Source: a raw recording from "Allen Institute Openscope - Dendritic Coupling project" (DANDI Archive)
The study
Awake, head-fixed mice, free to run on a wheel, watch Gabor-patch sequences and natural movies whose learned patterns are violated in later sessions. It asks whether coupling between apical dendrites and cell bodies of pyramidal neurons depends on how well visual input matches predictions.

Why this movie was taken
It is one of many recordings, not selected for its content, from a session without violations. Female mouse 698808 (Rbp4-Cre;Camk2a-tTA;Ai93, 87 days old), posteromedial visual area, expresses GCaMP6f in layer 5 pyramidal neurons (grey, brighter when calcium rises). Two-photon planes were recorded simultaneously: left, nominal depth 27 µm, aimed at apical dendrites; right, 345 µm, aimed at cell bodies. Planes can bleed into each other, so a bright cell may ghost at the same spot in the other panel. Contrast is fixed but separate, with a much narrower intensity range on the left, so brightness is not comparable across panels. Data were motion-corrected and denoised by the authors; three raw frames are averaged per frame (about 0.31 s), blurring fast events. Blank screen 0 to 9.8 s; then Gabor sequences to 50.1 s (four 0.3 s images, 0.3 s blank, every 1.5 s). Recorded running speed is 0 cm/s throughout. Scale not recorded.

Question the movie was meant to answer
Which structures in each plane change brightness, when, does this relate to the visual stimulus, and how do the two panels compare?

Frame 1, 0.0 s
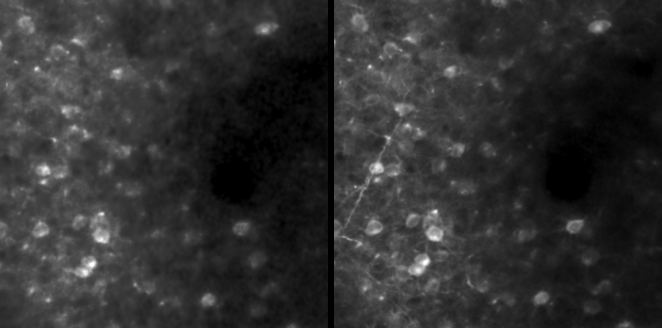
These are layer 5 pyramidal neurons of the posteromedial visual area, whose cell bodies collect basal input and send an apical dendrite up to a tuft in layer 1. Sensory drive is thought to arrive largely near the soma and contextual feedback largely on the tuft. Backpropagating spikes and dendritic calcium spikes can link the two compartments, and the experiment asks whether that coupling depends on how predictable the images are. GCaMP6f reports the calcium that enters during such events, so it follows spiking only indirectly.

The mouse is stationary before a blank screen, so any activity now would be spontaneous. In the deep plane, many somata show a bright cytoplasmic rim around a dimmer nucleus, as expected when GCaMP is excluded from the nucleus. A long, thin neurite, probably a dendrite, crosses the plane with side branches. The large dark void is probably a blood vessel, and the dim tissue around it may lie in its shadow.

The superficial plane should hold fine tuft branches, yet it repeats the same somata at matching positions, so much of its pattern is probably bleed-through from below. Brighter cells may have more calcium or simply more indicator; one frame cannot separate these.

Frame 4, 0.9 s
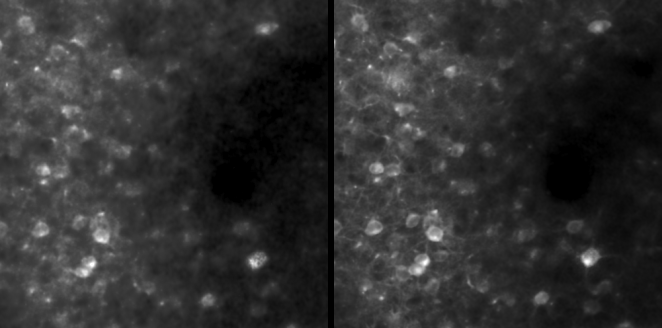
Individual layer 5 neurons are firing out of step while the screen is blank, so this activity is spontaneous. One soma below the vessel was dim until 0.3 s, then brightened sharply by 0.6 s and stayed bright. Short processes around it, probably proximal dendrites, became visible too, as expected if a burst of spikes opened voltage-gated calcium channels in soma and dendrites. Its neighbour nearer the vessel faded over the same period, probably as calcium from an earlier burst was cleared.

The long neurite had mostly faded by 0.3 s and was lost by 0.6 s, so its initial visibility reflected a calcium transient already ending. Its parent soma cannot be identified. A diffuse patch of neuropil in the densely labelled region brightened by 0.6 s, perhaps from fine dendrites or axons active together.

The superficial plane repeats both somatic changes at matching positions with the same soma shapes, which favours bleed-through over tuft activity and says nothing about coupling.

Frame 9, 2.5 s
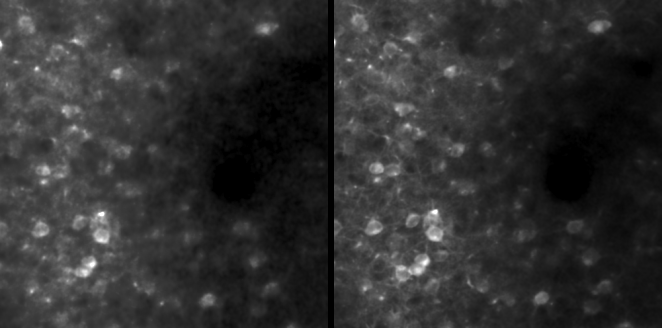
Spontaneous firing keeps moving between individual layer 5 neurons, with no stimulus to align it. The soma below the vessel has ended its calcium transient: it dropped sharply between 0.9 and 1.3 s, was nearly back to baseline by 1.6 s, and its proximal dendrites faded from view with it. This fits spiking that stopped or slowed, after which pumps and exchangers cleared the calcium and GCaMP6f released it. The neuropil patch also dimmed, so its brightening was transient too.

Other cells took over. A soma farther below the vessel rose modestly by 1.6–1.9 s, then faded. By 2.5 s a compact structure against one bright soma had brightened sharply, perhaps a dendrite base or part of another cell, and a soma beside the bright pair had also become clearer.

The superficial plane repeats the large decay and the compact brightening at matching positions, again favouring bleed-through. The newly bright soma is much less obvious there, so it adds no evidence of tuft activity.

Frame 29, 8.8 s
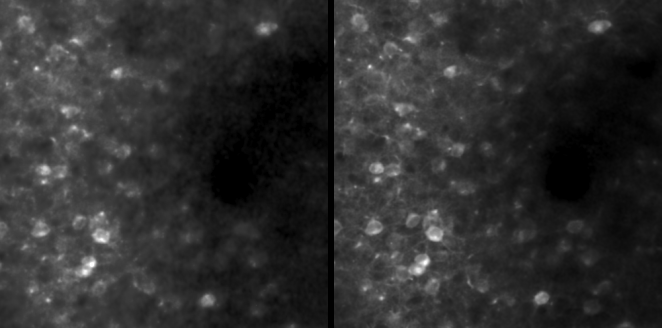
Two strong bursts in single layer 5 neurons dominate the rest of the blank period, which then becomes sparser and leaves a fairly quiet baseline one second before the first image. The compact structure above the polygonal soma peaks first, about threefold above rest at 2.8 s. A cell-sized body lights up there with one long and several short thin processes, so it is probably a neuron in its own right, its dendrites invaded by spikes. The signal then declines smoothly and is near rest by 4.4 s, while the polygonal soma hardly changes.

An angular soma in the upper labelled region follows, saturating at 3.8–4.1 s with a long process leaving it, and is still clearing its calcium at 5.7 s. A soma toward the vessel peaks at 3.2 s, short neurites in the labelled region at 2.8–3.8 s, and the soma well below the vessel at 4.4 s. Such staggered transients fit separate spike bursts, with no stimulus to align them.

A small process against another soma brightens at 4.7 s and again at 6.9 s while that soma stays at rest; it could be local dendritic calcium or another cell's neurite.

The superficial plane repeats the larger events at matching positions, as expected from bleed-through.

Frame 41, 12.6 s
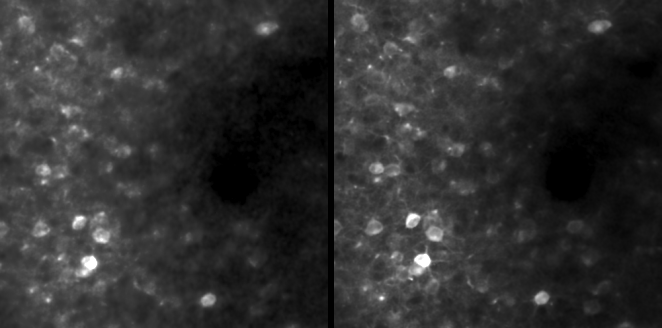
Image onset at 9.8 s does not recruit the layer 5 population as a whole. Over the first sequence most somata hold their baseline. Two cells rise separately: a spindle-shaped soma in the dim tissue beyond the vessel nearly doubles at 10.1 s and is back near rest by 10.7 s, when the soma far below the vessel about doubles. The first follows onset closely enough to be a response to the first image, but a single event cannot show it, and both are within the range of the earlier spontaneous events.

The strong response comes later and in few cells. Between 12.3 and 12.6 s, two nearby somata brighten sharply to about 2.5 times rest, one of them the upper member of the bright pair, while the cell touching it does not change. A thin process leaving the pair's cell also stands out, probably a proximal dendrite filled with calcium by a spike burst. This falls at the end of the second sequence, around its last image and the blank after it, and neither cell responded like this in the first, so tuning to one image, shared input or chance coincidence all remain possible. Repetition would be needed to tell.

The superficial plane repeats both somata with the same shapes, again favouring bleed-through.

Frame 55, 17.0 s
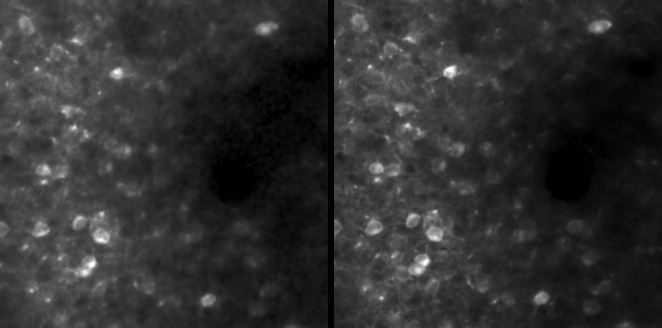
Firing stays sparse, but one layer 5 neuron now shows possible stimulus timing. Both somata that were bright at 12.6 s dim by 13.2 s and settle by 14.2 s as calcium is cleared. The one farther from the bright pair, an oval cell, then jumps again at 15.4 s, late in the fourth sequence as it did late in the second, while its partner stays low. It keeps rising to almost four times rest at 16.1 s, just after the fifth sequence starts, so it probably went on firing across the blank and the new onset. It does not start a new rise late in the third or fifth, so it may prefer particular images, but two events cannot exclude chance.

A small soma beside the pair peaks at 13.6 and 16.4 s, midway through the third and fifth sequences, and is dim between. It had also brightened more weakly at 11.7 s, early in the second, so it may follow some sequences loosely. Other cells respond singly: the soma far below the vessel peaks at 13.9 s, about threefold, and declines by 15.4 s, and one in the upper labelled region brightens at 17.0 s. The lack of a common rise argues against a population-wide response.

The superficial plane repeats the larger somatic events with matching shapes, so it still offers no clear tuft signal.

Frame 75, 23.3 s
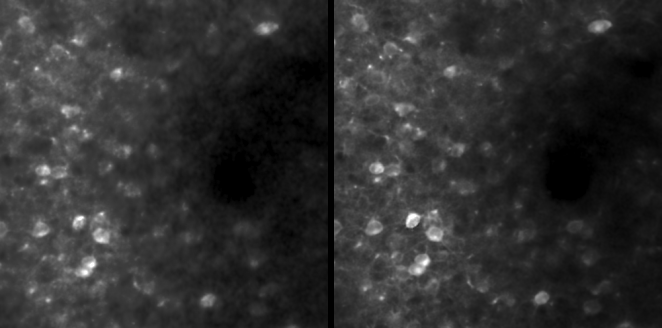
Layer 5 firing stays sparse through sequences six to nine, but the neuron with possible stimulus timing fires a third time. The oval soma near the bright pair, which rose late in the second and fourth sequences, is flat at 23.0 s and more than doubles by 23.3 s, in the blank after the ninth sequence or just as the tenth begins, while the cells touching it hold steady. Its three rises therefore all start near the end of a sequence, which fits a late image or its offset in some sequences only. In a related study, patch positions are fixed for each image but orientation changes from one sequence to the next (PMC10192216), so a tuned cell could respond this selectively. Three events are still too few to exclude chance.

Elsewhere single cells take turns. The soma in the upper labelled region peaks at 17.3 s and drops by 18.0 s, its thin process fading with it. A faint, ring-shaped soma on the vessel side peaks at 18.0 s, a cluster of neurites at 18.6 s, and the spindle-shaped soma beyond the vessel at 19.2–19.5 s together with a structure in the dim tissue nearby. Another soma in the upper region flares at 21.4 s.

The superficial plane repeats the oval soma's shape and rise, as expected from bleed-through.

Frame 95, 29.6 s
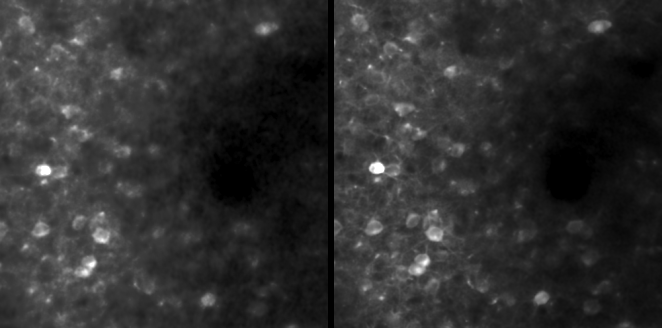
Several layer 5 neurons fire close together late in the tenth sequence, and two strong single-cell bursts follow. At 24.6 s the upper cell of the bright pair doubles while its neighbour stays steady, the spindle-shaped soma beyond the vessel rises about fourfold, and a compact structure below the labelled region flares. The small soma beside the pair has been active since 23.6 s, peaks at 24.0 s and rises again at 24.6 s. For the pair's upper cell this is the same point in the sequence as its burst at 12.6 s. Shared drive by a late image is possible, but most cells do not join.

The bursts are clearer still. The soma far below the vessel brightens about threefold at 26.5 s with thin processes radiating from it, probably proximal basal dendrites filled by backpropagating spikes. By 26.8 s these have lost about four fifths of their signal and the soma only about a third, as expected if thin dendrites clear calcium faster. At 28.4 s a soma at the far edge of the labelled region follows. It and its faint processes dip and rise again at 29.3 s, so it is probably still firing.

The superficial plane repeats the strong somata but hardly their dendrites, again fitting bleed-through.

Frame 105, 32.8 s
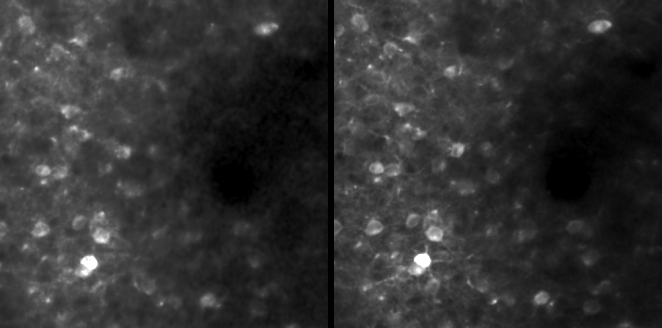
The upper cell of the bright pair fires its strongest burst yet, while the soma touching it barely changes. It is still near baseline at 32.5 s and saturates the display by 32.8 s. Thin processes appear with it, one short and one running a long way past its partner, probably proximal dendrites in which spikes opened calcium channels. This rise comes about half a second into the sixteenth sequence, whereas its bursts at 12.6 and 24.6 s both came near the end of a sequence, so its timing is not fixed.

Before that, an irregular, lobed structure above the far-edge soma flares almost threefold at 30.3 s, late in a sequence, with thin processes, and is near baseline by 31.5 s. The far-edge soma rises again at 29.9 s, its fine processes reappearing with it, before it clears its calcium by about 31.8 s. Its long plateau is therefore better explained by repeated bursts than by slow clearance. A soma in the upper labelled region brightens briefly at 30.6 s.

The superficial plane repeats the strong events with matching shapes, and the long dendrite faintly at most, again consistent with bleed-through.

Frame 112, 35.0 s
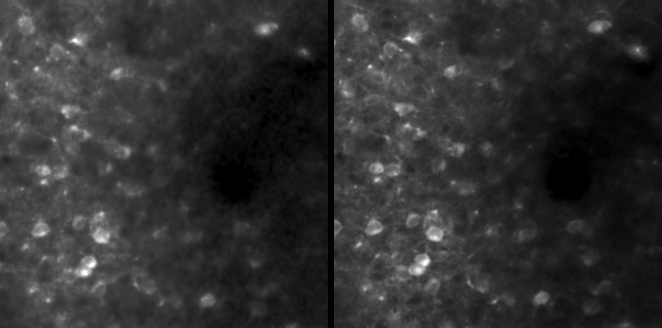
Activity passes from the upper cell of the bright pair to other single layer 5 neurons. That cell still saturates at 33.1 s, then clears most of its calcium by 34.4 s, with its long process fading early.

The angular soma in the upper labelled region, which also fired strongly before the first image, doubles at 33.1 s, holds that level to 33.7 s and rises to about three times rest at 34.0 s. A plateau with a second step suggests continued firing or at least two spike bursts. Straight processes, probably proximal dendrites, stand out at 33.1 s and again at 34.0 s and have faded by about 34.4 s, while the soma is still clearing at 35.0 s. The two rises fall late in the sixteenth sequence and early in the seventeenth, so they share no phase, and the cell needs no image to fire. A square soma on the vessel side flares only briefly, peaking at 33.1 s.

Late in the seventeenth sequence, a previously silent structure in the dim tissue beyond the vessel lights up at 34.7–35.0 s, about sevenfold above its very low resting signal, probably an out-of-focus soma with short processes.

The superficial plane repeats these events but hardly the straight processes, again favouring bleed-through.

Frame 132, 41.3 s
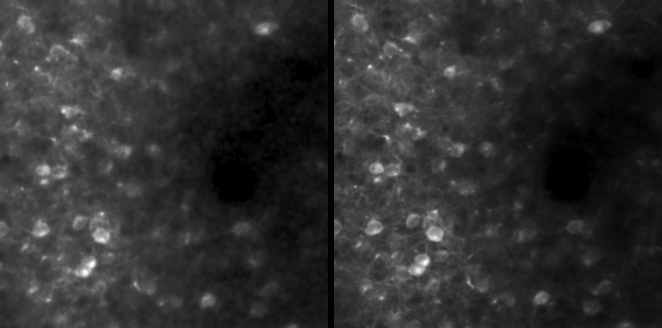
The long branching neurite seen before the stimulus fills with calcium again at 40.3 s and is nearly gone by 41.3 s. It follows the same path and branching, so it is the same process, probably a dendrite of a layer 5 neuron whose soma lies outside this plane or field. It was active once on a blank screen and once midway through a sequence, so it needs no image. It spans several soma diameters and passes over the far-edge soma, which burst around 28–30 s without the neurite lighting up and is therefore probably not its parent. Thin segments lower in the labelled region appear with it, perhaps the same arbor invaded by backpropagating spikes; an axon cannot be excluded.

Two cells are active together twice: a vessel-side soma, up more than threefold at 37.8 s and again at 40.3–40.7 s, and a small ring-shaped soma beside the bright pair at 37.8 and 40.7 s. Shared input is possible, although two coincidences prove little. A short process against a dim soma flares at 36.9 and 39.1 s, while that soma barely changes. The structure beyond the vessel had largely faded by 35.9 s.

The superficial plane repeats the flaring process but not the long neurite, again favouring bleed-through.

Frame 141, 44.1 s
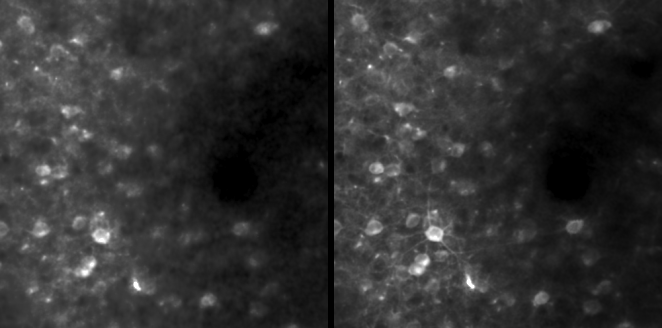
One layer 5 neuron above the bright pair fires what is probably a spike burst, making part of its dendritic arbor visible. At 44.1 s its polygonal soma brightens by about 40%, and thin dendrites stand out on several sides, as expected if backpropagating spikes opened calcium channels along them. One long dendrite runs toward the short process that flared at 39.1 s, which now saturates. That process may therefore belong to this neuron. But it also brightened at 36.9, 39.1, 41.9 and 43.5 s while the polygonal soma and the stretch between them stayed at rest, so local dendritic calcium or, more simply, another cell's neurite crossing there remains possible.

Earlier, the lobed structure that flared at 30.3 s fires again at 41.9–42.2 s, and the far-edge soma below it rises moderately to 42.9 s. In the dim tissue beyond the vessel, a bright structure with fine processes at the edge of the field rises about tenfold from its low resting level by 42.6 s, and a soma beside the vessel is also active. These events fall in the middle and end of one sequence and around the next onset; the final burst falls near a sequence's end, so no common timing emerges.

The superficial plane repeats the saturated process and the edge structure, but hardly the radiating dendrites, again favouring bleed-through.

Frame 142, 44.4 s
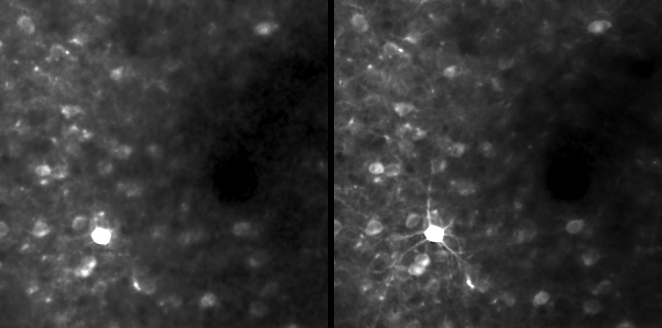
The polygonal layer 5 neuron's calcium rise is still building. Its soma now saturates the display and the bright rim around the nucleus is lost, while nearby cells, including the bright pair, hold steady. Dendrites seen faintly at 44.1 s are now bright on most sides, and two can be followed through branch points several soma diameters out. Such a wide rise fits a burst of spikes invading much of the proximal, probably mostly basal, arbor. The rise was under way in the blank before the sequence starting at about 44.3 s, so that onset cannot have triggered it.

The short process dims as the soma and the dendrite running toward it brighten. This opposite course weakens the suggestion that it belongs to this neuron, though an earlier local dendritic event already decaying remains possible. Separately, a compact segment flares beside a soma in the upper labelled region.

The superficial plane repeats the saturated soma and that flare, but almost none of the arbor, as bleed-through predicts.

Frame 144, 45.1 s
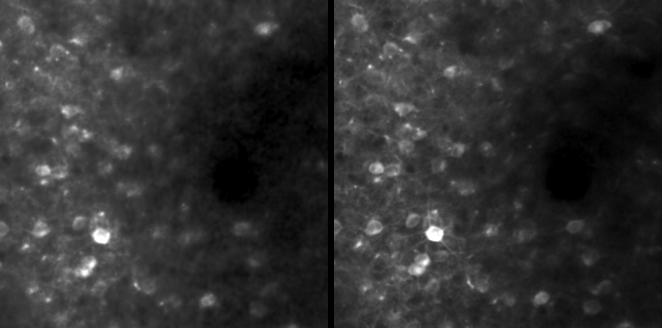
The polygonal layer 5 neuron's burst has probably ended, and its calcium is being cleared faster from the dendrites than from the soma. Its dendrites lose about two thirds of their signal by 44.8 s and only short, faint stretches remain at 45.1 s, whereas the soma is still very bright, with its nucleus just reappearing as a slightly dimmer centre. Thin dendrites have more membrane per volume, so their pumps and exchangers probably lower calcium sooner; in primary visual cortex, calcium signals in layer 5 neurons were likewise slower in the soma than in the dendrites (PMC6974354). Clipping hides the start of the somatic decay, but at 45.1 s the soma still keeps more than half of its rise.

The short process keeps dimming too, so its shared decline does not settle which cell it belongs to. The flare in the upper labelled region has largely faded by 44.8 s.

Early in the new sequence, a compact structure beside a soma in the lower labelled region brightens, and a small structure vesselward of the polygonal cell joins it at 45.1 s. These small, staggered rises again argue against a population-wide response.

The superficial plane repeats the soma's partial recovery, as bleed-through predicts.

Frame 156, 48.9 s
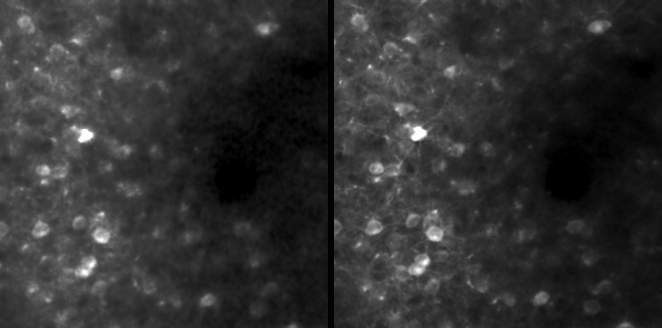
The compact, lobed layer 5 neuron in the middle of the labelled region fires its strongest burst so far, after those at 30.3 and 42.2 s. It rises first to almost twice rest at 47.9 s, early in a sequence, eases a little, then jumps by 48.5 s and saturates at 48.9 s, while the cells touching it hold steady. Thin processes radiate from it by 48.5 s, one running past the nearby pair of somata below, probably basal dendrites invaded by backpropagating spikes. The main rise is already strong before the onset at about 48.8 s, so that onset cannot have triggered it. The cell's bursts begin at different points of the sequence and show no fixed phase.

The polygonal soma dims mostly by 46.3 s, its nucleus again distinct from the rim, and then drifts slowly down. This completes the slower somatic clearance, after its dendrites. A structure between it and the vessel flares almost threefold at 46.0 s. The lower member of the bright pair rises alone at 47.0–47.3 s while its upper partner stays quiet, the reverse of the upper cell's bursts. Small structures toward the lower border of the tissue in view flare at 48.2–48.5 s.

The superficial plane repeats the saturated lobed soma but hardly its processes, again favouring bleed-through.

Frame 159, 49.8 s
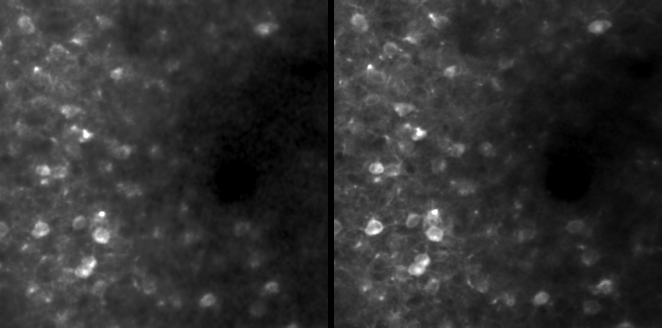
The lobed layer 5 neuron is clearing its burst while several other cells become active late in the sequence. Its signal falls steadily from 48.9 s, its upper process fades early, and by 49.8 s it has dimmed enough to show uneven structure inside, though it is still well above rest.

Below it, a straight neurite segment strengthens at 49.2 s, holds at 49.5 s and fades by 49.8 s. It brightened as the lobed soma dimmed, so I would now not assign that lower stretch to the lobed cell. Short segments elsewhere follow the same course, perhaps neurites of an out-of-plane neuron.

By 49.8 s, during the fourth image, a compact structure on a dim ring-shaped soma flares, and a soma across from it brightens along its rim. Another, below the vessel, has been rising since 49.5 s. Shared input is possible, but most neighbours stay steady and one coincidence proves little.

The superficial plane repeats the lobed soma's decay and the compact flare, but not the straight neurite, again favouring bleed-through.

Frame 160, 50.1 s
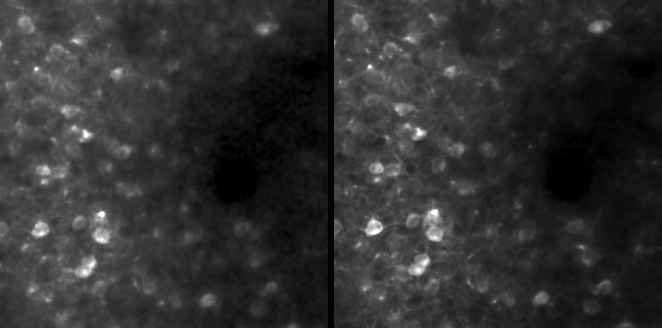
The small group of layer 5 neurons that became active during the last image now splits. Only the soma well below the vessel is already quieting, losing more than half of its rise within one frame. The compact structure on the ring-shaped soma and the soma that brightened along its rim both climb a little further into the blank after the sequence, to about 1.8 times rest. Their calcium is still accumulating, which fits firing that continued past the end of the fourth image, or an indicator still catching up with a burst that has just ended. Their common start fits shared input, but the different courses afterwards show that they are not simply switched on and off together, and nothing here shows that the image drove them. The lobed neuron keeps dimming slowly.

Meanwhile a short process against another ring-shaped soma below the vessel brightens, and the signal now continues along the near side of that soma, whose remaining rim changes little. It could be the base of a dendrite belonging to this cell or a neurite crossing it. The rise spans the last image and the following blank, so its trigger is unclear.

The superficial plane repeats the somatic changes but barely the process, so it still provides no separate tuft signal from which to judge coupling.

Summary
Layer 5 pyramidal neurons combine input near the soma with input to an apical tuft. Spikes and dendritic calcium events can link these compartments, and GCaMP6f reports the resulting calcium. Here the neurons were active sparsely, mostly one or a few at a time, both before the images (a soma below the vessel at 0.6–0.9 s, a compact cell at 2.8 s, an angular soma at 3.8 s) and during them. The same cells fired repeatedly: the oval soma at 12.6, 15.4–16.1 and 23.3 s, the upper cell of the bright pair at 12.6, 24.6 and 32.8 s, the lobed cell at 30.3, 42.2 and 48.9 s. A long branching neurite lit up both on the blank screen (0 s) and at 40.3 s.

At 44.1–44.4 s a polygonal neuron filled with calcium along with much of its proximal dendritic arbor, probably through a spike burst. Its dendrites had almost faded by 45.1 s and its soma mostly by 46.3 s, as expected from calcium clearance. Between events most cells returned to similar resting levels, so nothing suggests lasting change across the population.

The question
The movie answers this partly. In the deep plane, single somata, nearby dendrites and unassigned neurites brighten. Calcium rises were no more frequent during the sequences (about 3.9 per second over all structures) than on the blank screen (4.6), and were spread over all parts of the sequence without a phase preference beyond chance. The best candidate for stimulus timing is the oval cell, whose three rises all began near a sequence's end; the upper cell of the pair did so twice but not the third time. Weak or image-specific tuning could be missed in 40 s.

The superficial plane is almost a copy of the deep one: the average images match closely, even in the vessel's shadow, and the strongest superficial changes nearly all have a deep counterpart, typically at about 4% of its raw size. Thin dendrites come through more weakly still. A later recording from this mouse, at a nominal 12 µm, instead shows branching surface vessels and fine puncta without somata. The superficial panel here is thus explained by bleed-through. It does not answer the coupling question, and tuft silence cannot be inferred.

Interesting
First, dendrites lost signal before their soma: about four fifths against one third between 26.5 and 26.8 s, and again at 44.4–46.3 s. Slower somatic kinetics are known for layer 5 neurons in visual cortex (PMC6974354); the dendrites' high surface-to-volume ratio may be the cause. I am fairly sure of the order, less of the cause, because the somatic peaks were clipped. Faster, unclipped imaging during evoked spikes, with extrusion blocked in slices, would test this.

Second, a short process flared at 36.9, 39.1, 41.9 and 43.5 s without the polygonal neuron, whose dendrite runs toward it, and then with it at 44.1 s. This could be a local dendritic event or, more simply, another cell's neurite; my confidence is low. Sparse labelling with volumetric tracing would identify its parent, and simultaneous somatic recording would show whether it can activate without spikes.

Third, the two touching cells of the bright pair behaved independently: the upper fired without the lower at 12.6, 24.6 and 32.8 s, the lower without the upper at 47.0–47.3 s. Different inputs, excitability or local inhibition could explain it. Repeated-image trials with paired recordings would separate these.

